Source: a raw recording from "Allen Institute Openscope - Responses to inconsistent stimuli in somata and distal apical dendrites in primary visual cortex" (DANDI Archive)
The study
Mice were habituated to head-fixation on a running disc and to visual sequences with consistent features; inconsistent events were then introduced over several two-photon imaging sessions. Each mouse was imaged in one plane of primary visual cortex: cell bodies or distal apical dendrites of layer 2/3 or layer 5 pyramidal neurons.

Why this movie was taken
It is one of 50 sessions collected to compare responses across these planes and sessions; this excerpt was not chosen for its content and may be uneventful. Awake male mouse 433458 (Rbp4-Cre_KL100;Camk2a-tTA;Ai93, 108 days old), session 2 of 4; layer 5 cell bodies, 375 µm deep. One greyscale panel: GCaMP6f, brighter when calcium rises with neuronal activity. Squares flow rightward (nasal to temporal) at 50 degrees/s throughout; 25% reverse direction from 16.2 to 18.2 s. Running speed is 0 until about 34 s, then 2-7 cm/s; pupil diameter is 0.24-0.36 mm before and 0.55-0.65 mm after. The clip lasts 47.58 s (160 frames, about 0.3 s each, each averaging 9 raw frames, so faster changes are blurred). Pixels 0.781 µm, field about 383 µm. Motion-corrected by the authors, lightly smoothed, fixed contrast; bleaching uncorrected; may be rotated or mirrored.

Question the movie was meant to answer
Does fluorescence of layer 5 cells change over time, and is any change related to the inconsistent flow or to running and pupil size?

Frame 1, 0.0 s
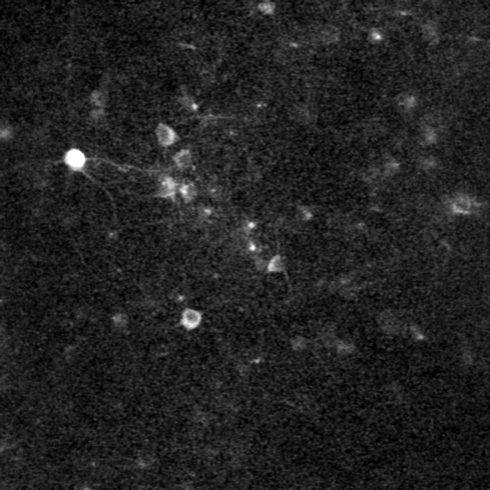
Layer 5 pyramidal neurons are the main output cells of visual cortex: they gather local and feedforward input on basal dendrites, send an apical dendrite toward the surface where feedback arrives, and project to other cortical and subcortical targets. When they fire, calcium enters through voltage-gated channels and GCaMP6f brightens, then fades over several hundred milliseconds, so each averaged frame reports recent spiking rather than single spikes. The session will test whether these cells respond when a quarter of the squares reverse direction, and later when the mouse starts running and its pupil widens, a sign of rising arousal.

For now the mouse is still, its pupil is small and the flow is consistent. A sparse set of somata stands out from a dim background. Several are rings with dark centres, as expected when GCaMP stays in the cytoplasm and out of the nucleus. Small bright spots between them are probably dendrites crossing the plane. One round soma is saturated right across its nucleus, with its thin dendrites also visible; it may be highly active, or it may be overfilled with indicator, as seen in some unhealthy GCaMP-expressing cells. One frame cannot separate activity from expression level, so this is only a baseline.

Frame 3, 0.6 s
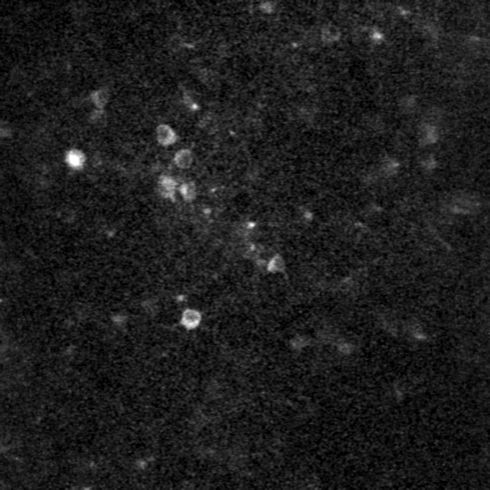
The brightest neuron is coming down from a burst of firing that began before the clip. Its dendrites fade first, nearly lost by 0.3 s and gone by 0.6 s, while the soma stays saturated until it dims in the last frame. That pace fits calcium being pumped out and GCaMP6f releasing it after spiking stops. Thin dendrites have more membrane per volume and usually clear calcium faster, although saturation could also hide an early fall in the soma. This favours activity over the earlier alternative of overfilling, but does not exclude it: the soma is still bright across its centre.

A blurred, slightly out-of-focus soma at the far edge and one small process near the central cells also dim, while the ringed somata hold nearly steady. A small shift in depth may contribute, since some cell outlines change slightly, but such uneven dimming points mainly to separate cells ending their own activity. Flow and behaviour have not changed, so this is probably ongoing firing.

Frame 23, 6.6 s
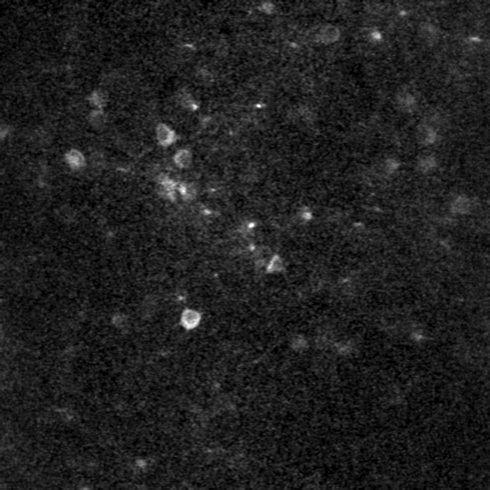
The brightest neuron finishes clearing its calcium, and the rest of the population fires sparsely and out of step. That soma falls steeply by 1.5 s, settles to a dim level by about 3.6 s, and recovers slightly at 6.6 s, now with a paler centre. A nucleus permanently filled with indicator should not empty this way, so the earlier overfilling idea now looks unlikely; the saturation was mostly activity. The late rise is probably a few new spikes, as it is gone again in the next frame or two.

The strongest new burst comes from the lower of the paired ringed somata near the central cluster. It saturates across its nucleus at 2.1 s with thin branches lit, then is back to a ring within a second, and a wedge at the lower side of the irregular soma beneath it lights 0.3 s later with a process running from it. A process at the field edge flares at 2.4-2.7 s. Smaller turns follow: a process beside the central cluster flares at 1.5 s, a round soma beyond the central group at 4.8 s, a far ringed soma at 5.7 s.

The brightest, isolated ringed soma stays nearly constant, so its brightness may reflect expression or steady firing. With flow consistent and the mouse still, these transients probably reflect ongoing, cell-specific input rather than a shared drive.

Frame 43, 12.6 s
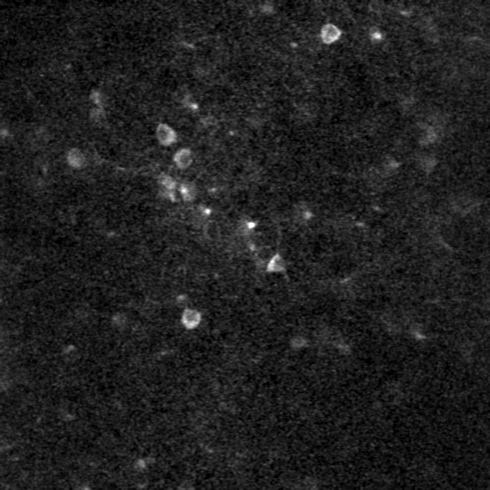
Two layer 5 neurons fire together, one of them for the second time, while the flow is still consistent and the mouse is still. The far ringed soma first gives a short burst alone at about 8 s, bright around a dark nucleus and gone in the next frames. The triangular soma next to the central cells then starts to rise at 11.7 s and saturates at 12.0 s, with thin dendrites on opposite sides lit with it, one already faintly visible at 9.6-10.5 s. That fits spikes travelling back from the soma and opening calcium channels in the dendrites. Because they run within the plane, they are probably basal or oblique branches rather than the apical trunk.

The far ringed soma fires again in the same 12.0 s frame, peaks at 12.3 s and is still bright at 12.6 s, when the triangular cell has already dimmed. The two start together but the second keeps its calcium longer, probably because its spiking lasts longer. A process in the central group also brightens at 12.0-12.6 s. A shared input could align them, but chance is as likely, since the far cell fired without the triangular one four seconds before.

Most other somata stay steady, which argues against a whole-plane depth shift. Each cell probably follows its own inputs, perhaps squares crossing its receptive field. The reversal has not begun, so this is baseline variability.

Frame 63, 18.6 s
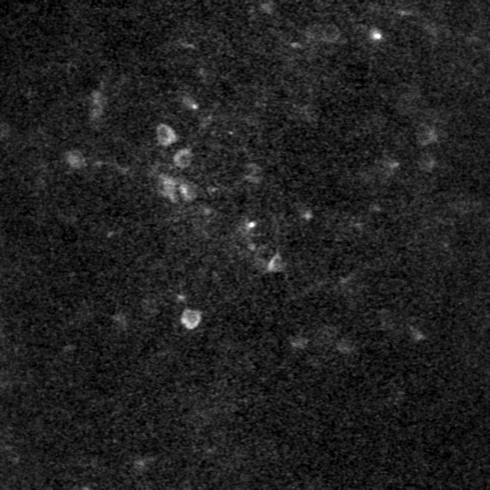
The layer 5 population keeps firing sparsely through the flow reversal, with no shared response. The far ringed soma ends its burst, falling nearly to background by 13.5 s. At that moment a compact bright spot and fine branches radiating from it light up together, then mostly fade by 14.7 s. This is probably an apical trunk cut in cross-section, with oblique branches in the plane, carrying a brief burst from a cell whose soma lies deeper. The triangular neuron fires again at 15.0-15.6 s, before the reversal, and is already declining when the squares turn.

In the frame where the reversal starts, at 16.2 s, a faint soma and some thin branches on the far side of the field light for that frame only; its onset is too close to the change to separate the two. The lower of the paired ringed somata then brightens at 16.5 s alone, and the round soma beyond the central cells rises modestly at 16.5 and 17.7 s. As consistent flow returns, a spot next to the far ringed soma gives its brightest signal so far, at 18.3 s, and fades within a second. Each timing fits a response to the changed direction, to the violation or to its end, but transients as large occurred before, and the second half-interval is if anything quieter than the first. One event cannot separate these from ongoing firing.

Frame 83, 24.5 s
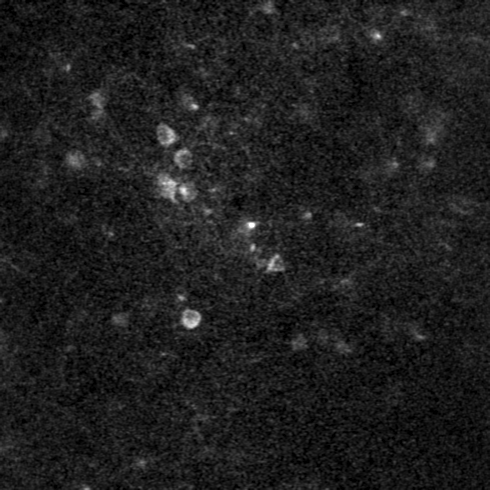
The layer 5 population stays quiet after consistent flow returns, with single cells and small processes taking brief turns. The compact bright spot in the central group flares at 19.5 s with a faint halo, subsides within about half a second, flickers weakly, then brightens again at 24.2-24.5 s. It is probably an apical trunk or dendritic base cut across, reporting brief firing in a cell whose soma lies mostly out of the plane. The first flare comes about a second after the flow change, but the second has no such trigger, so ongoing firing explains both at least as well.

Somata act separately too. A dim soma to one side of the isolated ringed cell brightens at 20.0-20.3 s and is gone by 20.6 s; a small process near one edge lights for one frame at 22.1 s; and another dim soma, beyond the side neuron that was brightest at the start, brightens at 23.0-23.3 s. A process farther across lights up at 24.5 s. The triangular neuron has no new burst, and the bright ringed somata hold nearly steady. With the mouse still, nothing suggests a lasting, shared after-effect of the reversal.

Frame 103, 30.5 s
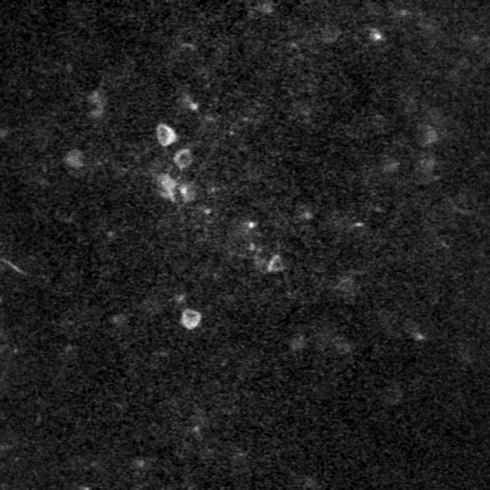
Layer 5 firing picks up while the flow is consistent and the mouse is still not running. In the first part, at 25.7-26.3 s, a far ringed soma and two small processes light, and the lower paired ringed soma saturates across its nucleus at 26.0 s with fine branches, clearing within a second. A small spot below the isolated ringed cell flares at 26.3 s.

A second group follows. At 28.4 s a soma near the field edge lights with a hot spot on one side, probably the base of a dendrite, and in the same frame a process between a side soma and the central cluster, thin dendrites below that cluster and a spot lower in the field brighten. At 29.0 s the upper paired ringed soma saturates with at least three dendrites lit, and one frame later, as those fade, the irregular cell body below the pair bursts with branches of its own. Both are declining by 29.6 s; the ringed one keeps a bright rim to 30.5 s. A dendrite segment at the edge brightens last.

Dendrites and soma lighting together fit spikes back-propagating into the basal arbor. The pupil widens modestly over this stretch, from about 0.24 to 0.33 mm, so a small rise in arousal may favour the firing; in other work noradrenergic and cholinergic axons also track pupil dilation in mice that stay still [PMC5105162]. Only a subset takes part, and chance overlap remains plausible.

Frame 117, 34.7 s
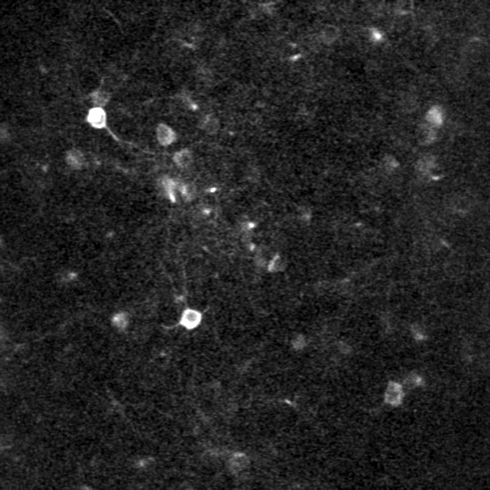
The layer 5 population moves from sparse, scattered firing to widespread activity around the time the mouse starts running, the first broad shift in this clip. The first signs come slightly early: the triangular neuron rises modestly at 32.9 s, a small spot near the central cluster and the far ringed soma brighten at 33.5 s, and a soma in the lower field follows at 33.5-33.8 s. By 34.1 s a soma to one side of the bright, isolated ringed cell flares with its dendrites, peaking at 34.4 s, and cells at distant edges of the field rise. By 34.7 s that soma is dimming, while the isolated ringed cell and a far soma beyond the paired rings brighten strongly, their dendrites lit too, as expected from spike bursts.

In other work, noradrenergic and cholinergic axon activity rises with pupil dilation and running, and leads spontaneous dilation by about half a second to a second [PMC5105162], so arousal could already have been rising just before the disc moved. Acetylcholine also makes layer 5 cells of visual cortex more responsive [PMC11281783]. Some such drive, with motor-related input, probably acts here, but unevenly: the paired ringed somata show no burst. Running also seems to shift the plane slightly, since the pair's rings blur, but lit dendrites and a saturated soma argue for real firing. The flow is unchanged, so the reversal is an unlikely cause.

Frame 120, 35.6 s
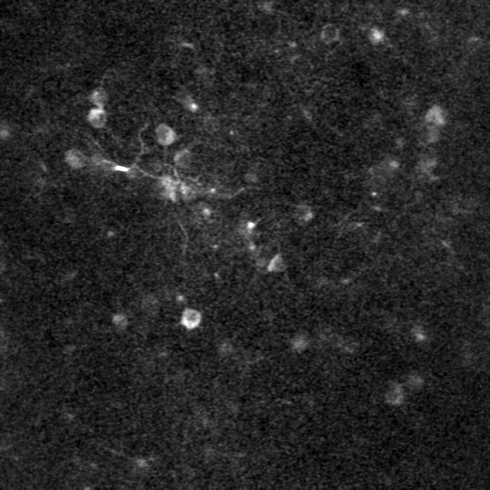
The running-onset activity passes from one set of layer 5 neurons to another rather than holding the whole population active. The isolated ringed cell and the far soma lose their dendritic signal first, mostly by 35.0 s, while their somata dim more slowly, as expected after short bursts. A ringed soma on the opposite side of the field peaks at 35.0 s and is weak by 35.6 s.

Meanwhile a dendrite, only a faint fragment at 35.0 s, lights up at 35.3 s with branches reaching into the central cluster, and stays lit. Such a rise along many branches within one frame probably reflects spikes spreading back from an out-of-plane soma, perhaps with local dendritic calcium spikes; this sampling cannot tell which. The saturated stretch is probably a thicker trunk or dendritic base.

Running may also have shifted the depth, since one distant ring sharpens as others blur, so part of the dendrite's appearance could be movement into focus.

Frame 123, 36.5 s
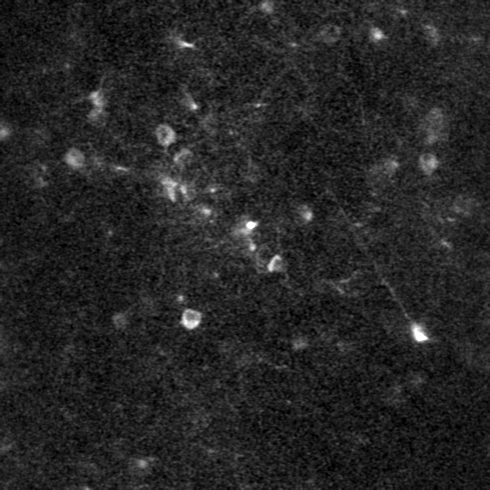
Layer 5 activity during running keeps moving between cells, each burst lasting about a second or less. The branched dendrite loses most of its fine-branch signal by 35.9 s, and its thick, saturated stretch fades by 36.5 s, as expected if thin branches clear calcium fastest. That quick loss favours a real transient, though depth movement may still contribute.

As it fades, a process near one edge flares with short branches at 35.9 s and weakens by 36.5 s, while fine dendrites near the opposite edge light only briefly. A soma across the field then brightens at 36.2 s and saturates at 36.5 s, now with a long, straight, thin process. This is probably a basal dendrite filled with calcium by back-propagating spikes, although an axon is possible. The presumed apical trunk in the central group also brightens at 36.5 s.

The bright isolated ringed cell stays nearly steady, so running-related drive is probably filtered by each cell's own inputs. Some other rings sharpen or blur, consistent with small depth shifts.

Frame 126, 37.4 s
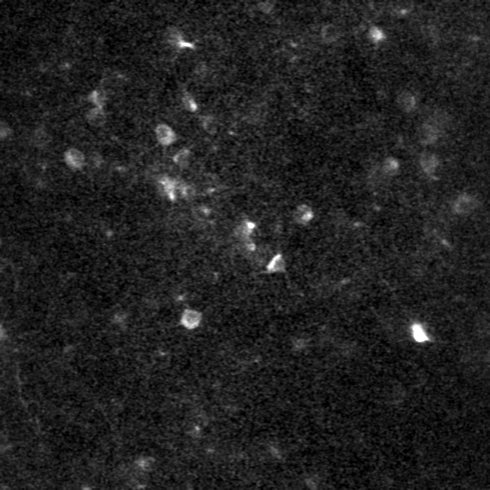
The neuron with the long process sustains its burst longer than most cells have during running. Its soma stays saturated through 37.4 s, about a second after it first saturated, so spiking probably continued or was strong enough to load it heavily. Its thin process is still lit at 36.8 s, loses its far half by 37.1 s and is nearly gone by 37.4 s. Faster calcium clearance in thin branches would explain this, though the process may also have slipped out of the plane.

Other cells take shorter turns. The round soma beyond the central group brightens at 36.8 s, peaks at 37.1 s with one saturated side, and is fading by 37.4 s. A ringed soma near the field edge rises and falls alongside it. The triangular neuron, silent at running onset, brightens at 37.4 s with a short dendrite at its base, as the presumed trunk nearby dims. Such staggered recruitment suggests that arousal makes firing likelier while each cell's own input sets its timing.

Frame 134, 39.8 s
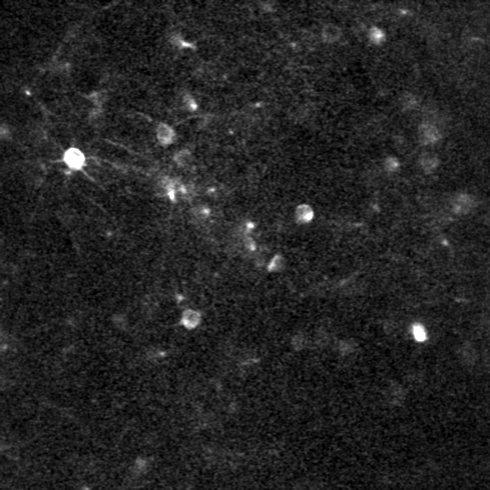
The side neuron that was brightest when the clip began bursts again, now with the mouse running, while activity elsewhere keeps changing hands. Its soma is a dim ring through 38.9 s and only slightly brighter at 39.5 s, then is almost entirely saturated at 39.8 s, with fine dendrites radiating in several directions. Such a rapid rise suggests many spikes in quick succession, with back-propagation opening calcium channels along its basal branches. The same cell therefore fires strongly both still and running. Fine branches near the upper ringed soma also light up, but their parent cell is unclear.

The neuron with the long process shows a second burst rather than a slow fade: its process, almost dark at 37.4 s, lights again along about 120 µm at 38.0 s as the soma reaches its peak, then disappears by 38.6 s. Repeated firing explains why the soma is still saturated more than three seconds after it began.

Other activity is brief. A soma in the lower field fires with short dendrites at 38.0 s; the triangular neuron dims by 38.3 s, when a far ringed soma, a spot in the central group and a small process flare. The round soma beyond the central group fires again from 39.5 s. With flow unchanged, arousal may favour these bursts, but their timing remains cell-specific.

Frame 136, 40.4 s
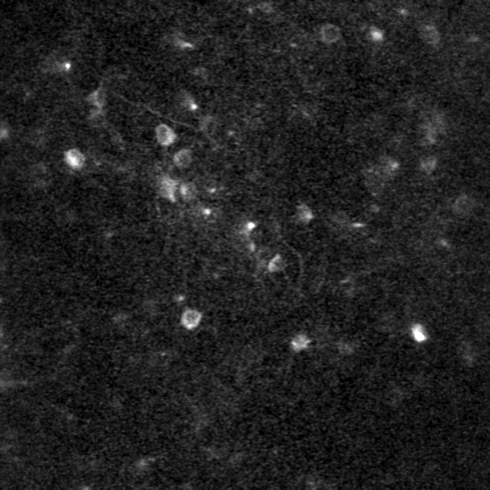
The neuron at the side of the field stops its strong burst, and another takes over. Its radiating dendrites are almost gone by 40.1 s, while its soma is already a bright ring around a slightly darker nucleus and dims further by 40.4 s. Soma and branches losing over half their signal within about half a second fits a short, intense burst rather than repeated firing, and matches how this cell cleared at the start of the clip. The neuron that had the long process fades much more slowly: its saturated area only about halves between 39.8 and 40.4 s. Its firing has probably slowed rather than stopped, although stronger calcium buffering could also prolong its signal.

The round soma beyond the central group also fades. At 40.4 s a soma in the lower part of the field, faint until 40.1 s, brightens abruptly, as do a spot near one edge and a small process beyond the round soma. A long, thin process also appears beside the upper ringed soma; it could be a dendrite or axon of an out-of-plane cell. Several rings sharpen in the same frame, so a depth shift during running may have brought some of these structures into focus.

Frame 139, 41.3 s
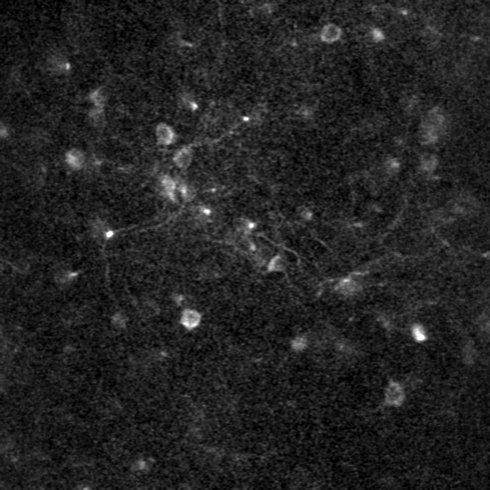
Layer 5 firing briefly changes from cells taking turns to many cells active together. First, the lower soma finishes its burst: a thin dendrite below it shows at 40.7 s and is lost by 41.0 s as the soma dims. The far ringed soma and a small bright spot beside the irregular soma, separate from the presumed trunk, also brighten at 40.7 s, then weaken.

At 41.3 s, the compact spot with radiating branches last seen firing at 13.5 s, another spot on a long process, a blurred soma with a long dendrite, and a ringed soma in the lower field all light up within one frame. Fine dendrites near the triangular neuron appear too. The first spot lights the same branches as before, running toward the central cluster, so it is a fixed structure firing again, probably the apical trunk of a deeper cell loaded by back-propagating spikes. The blurred soma lies just out of the plane.

Most established rings look much the same at 41.0 and 41.3 s, so a depth shift alone is unlikely. Shared input during arousal could align these bursts, but flow is unchanged and chance overlap remains possible. The neuron that had the long process is still dimming slowly.

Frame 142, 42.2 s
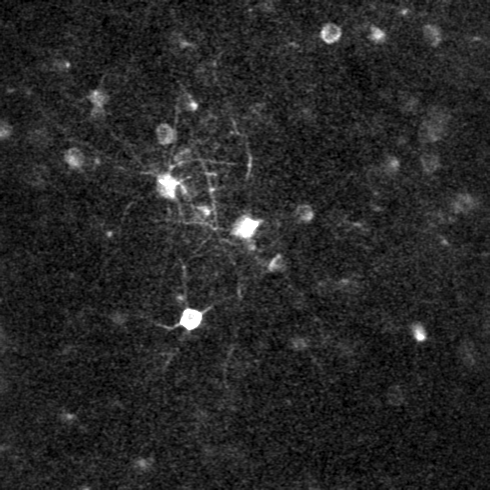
Three layer 5 neurons around the central group burst almost together, right after the previous cluster of activity clears. The branches lit at 41.3 s are nearly gone by 41.6 s, and the lower ringed soma fades more slowly. The far ringed soma near the field edge then peaks at 41.9 s and declines. The isolated ringed cell begins rising at 41.9 s, and by 42.2 s is saturated nearly across its nucleus, with three dendrites lit. The irregular soma below the pair flares abruptly in that last frame, with branches spreading in several directions.

A central compact spot grows from 41.6 s into a saturated, soma-sized body by 42.2 s, so this spot is more likely part of a soma or its dendritic base than a separate apical trunk. Slight depth movement may help reveal it, but the nearly unchanged triangular neuron and upper paired ring argue for real firing. Crossing dendrites cannot all be assigned to a parent. Shared input during running is plausible, though local recurrent excitation or chance could also align these bursts.

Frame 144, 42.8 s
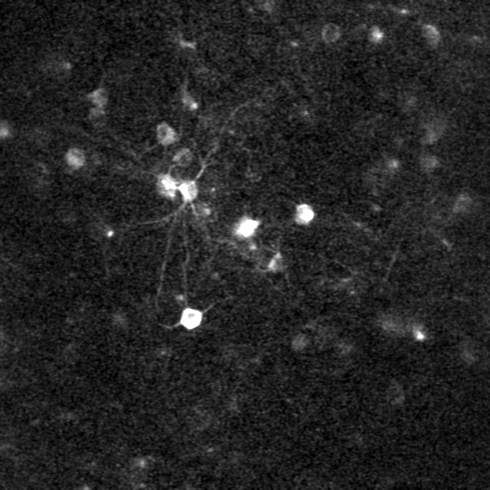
The near-synchronous burst breaks up, and a neighbouring layer 5 neuron fires next. The irregular soma loses nearly all its radiating dendrites by 42.5 s and its body dims, a short burst clearing. At 42.8 s the cell pressed against it, only a faint patch at 42.5 s, lights up with a forked branch on one side and several long, thin dendrites on the other. So many branches filling within one frame suggests spikes back-propagating through much of its in-plane arbor. Contact between the somata does not show that one drove the other; common input is equally plausible.

The round soma beyond the central group rises at 42.5 s and is nearly saturated by 42.8 s, while the far ringed soma near the edge fades to a dim ring. The isolated ringed cell stays saturated in its cytoplasm as its nucleus darkens; its dendrites dim, then recover slightly, perhaps from further spikes. Some outlines change at 42.8 s, so a small depth shift may reveal extra branches.

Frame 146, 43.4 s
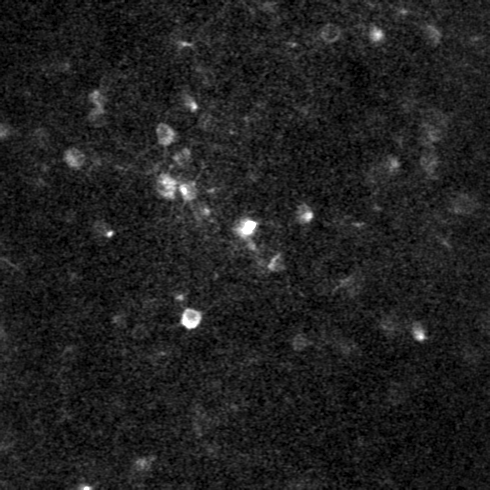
The burst around the central group winds down, and calcium clears in the order expected from dendrite thickness. In the neuron pressed against the irregular soma, the longest, thinnest branches are nearly lost by 43.1 s, while the thicker forked branch and short stretches near the soma remain lit. By 43.4 s these have mostly faded too, and the soma has dimmed except for one bright side. This favours a brief burst with back-propagating spikes over branches merely moving through focus, though a depth shift may still contribute.

The round soma beyond the central group fades alongside it. The isolated ringed cell loses its dendrites by 43.1 s but keeps a bright cytoplasmic ring, whereas the central soma-sized body stays saturated, so it may still be spiking. A crescent-shaped soma near the far edge, beyond the far ringed soma, and a process at the opposite edge brighten briefly at 43.1 s, and the trunk-like spot that fired at 41.3 s lights again. At 43.4 s a structure cut by another edge of the field brightens. The mouse is still running, so arousal alone does not hold these cells active together.

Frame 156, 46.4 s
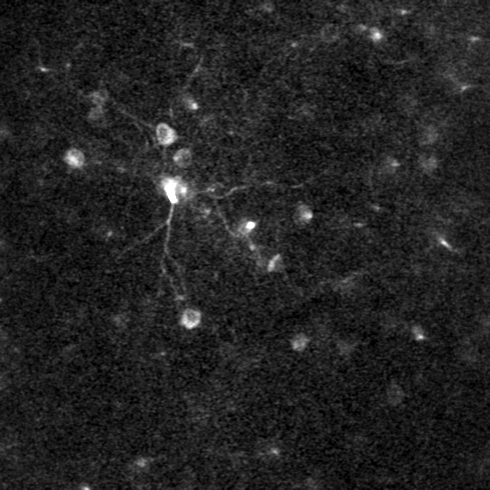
One layer 5 neuron now fires the most extensive burst of the late running period, after about two seconds of scattered activity. It is a wedge-shaped soma overlapping the lower side of the irregular one. The wedge brightens alone at 44.6 s and again at 46.1 s; by 46.4 s it is saturated, with a thick dendrite that divides below it and thin branches extending roughly 100 µm to one side. Its timing and its descending dendrite differ from those of the irregular soma that burst with the central trio at 42.2 s, so these are probably two neurons, one partly above the other. Spikes back-propagating into its arbor probably load these branches. Sparse changes in established rings argue against depth shift as the main cause, although branches near the upper paired ring cannot be assigned securely to this cell.

Just before, at 46.1 s, the side neuron that burst at 39.8 s and the upper paired ringed soma brighten together, then fade. Earlier, the trunk-like spot fires again at 44.6 s, the structure at the field edge peaks at 44.3 s, and a ringed soma low in the field at 45.2 s; the lower-field soma and the round soma beyond the central group follow at 45.8 s. The central body shrinks to a compact bright spot beside a dim soma, suggesting slowing activity and a dendritic base still loaded with calcium. Continued running thus still accompanies selective bursts, not uniform activation.

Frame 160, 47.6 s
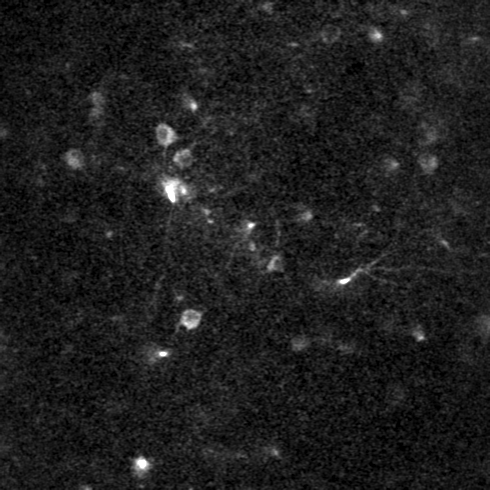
Bursting spreads to new layer 5 neurons while the wedge-shaped soma keeps firing. By 46.7 s the lower paired ringed soma is bright around its nucleus, with a dendrite that branches away from the central group; by 47.0 s its branches and most of the wedge cell's have nearly cleared. The wedge soma itself stays largely saturated, and its divided dendrite is partly lit again at 47.3 s before fading by 47.6 s, so it is probably spiking repeatedly rather than only clearing one burst.

Also at 47.3 s, a soma near the field edge saturates with faint dendrites, and a thick process with a fork lights up beyond the triangular neuron. It lies where the blurred soma with the long dendrite fired at 41.3 s, so it is probably the base of that cell's dendrite, the soma lying just out of the plane. Its thin branches extend farther at 47.6 s, so the cell is probably still firing. A spot near the isolated ringed cell, itself steady, saturates last.

The clip ends with frequent, staggered bursts accompanying running and a wide pupil, whereas the reversal evoked no clear shared response. With one reversal and one running bout, this is association, not proof of cause.

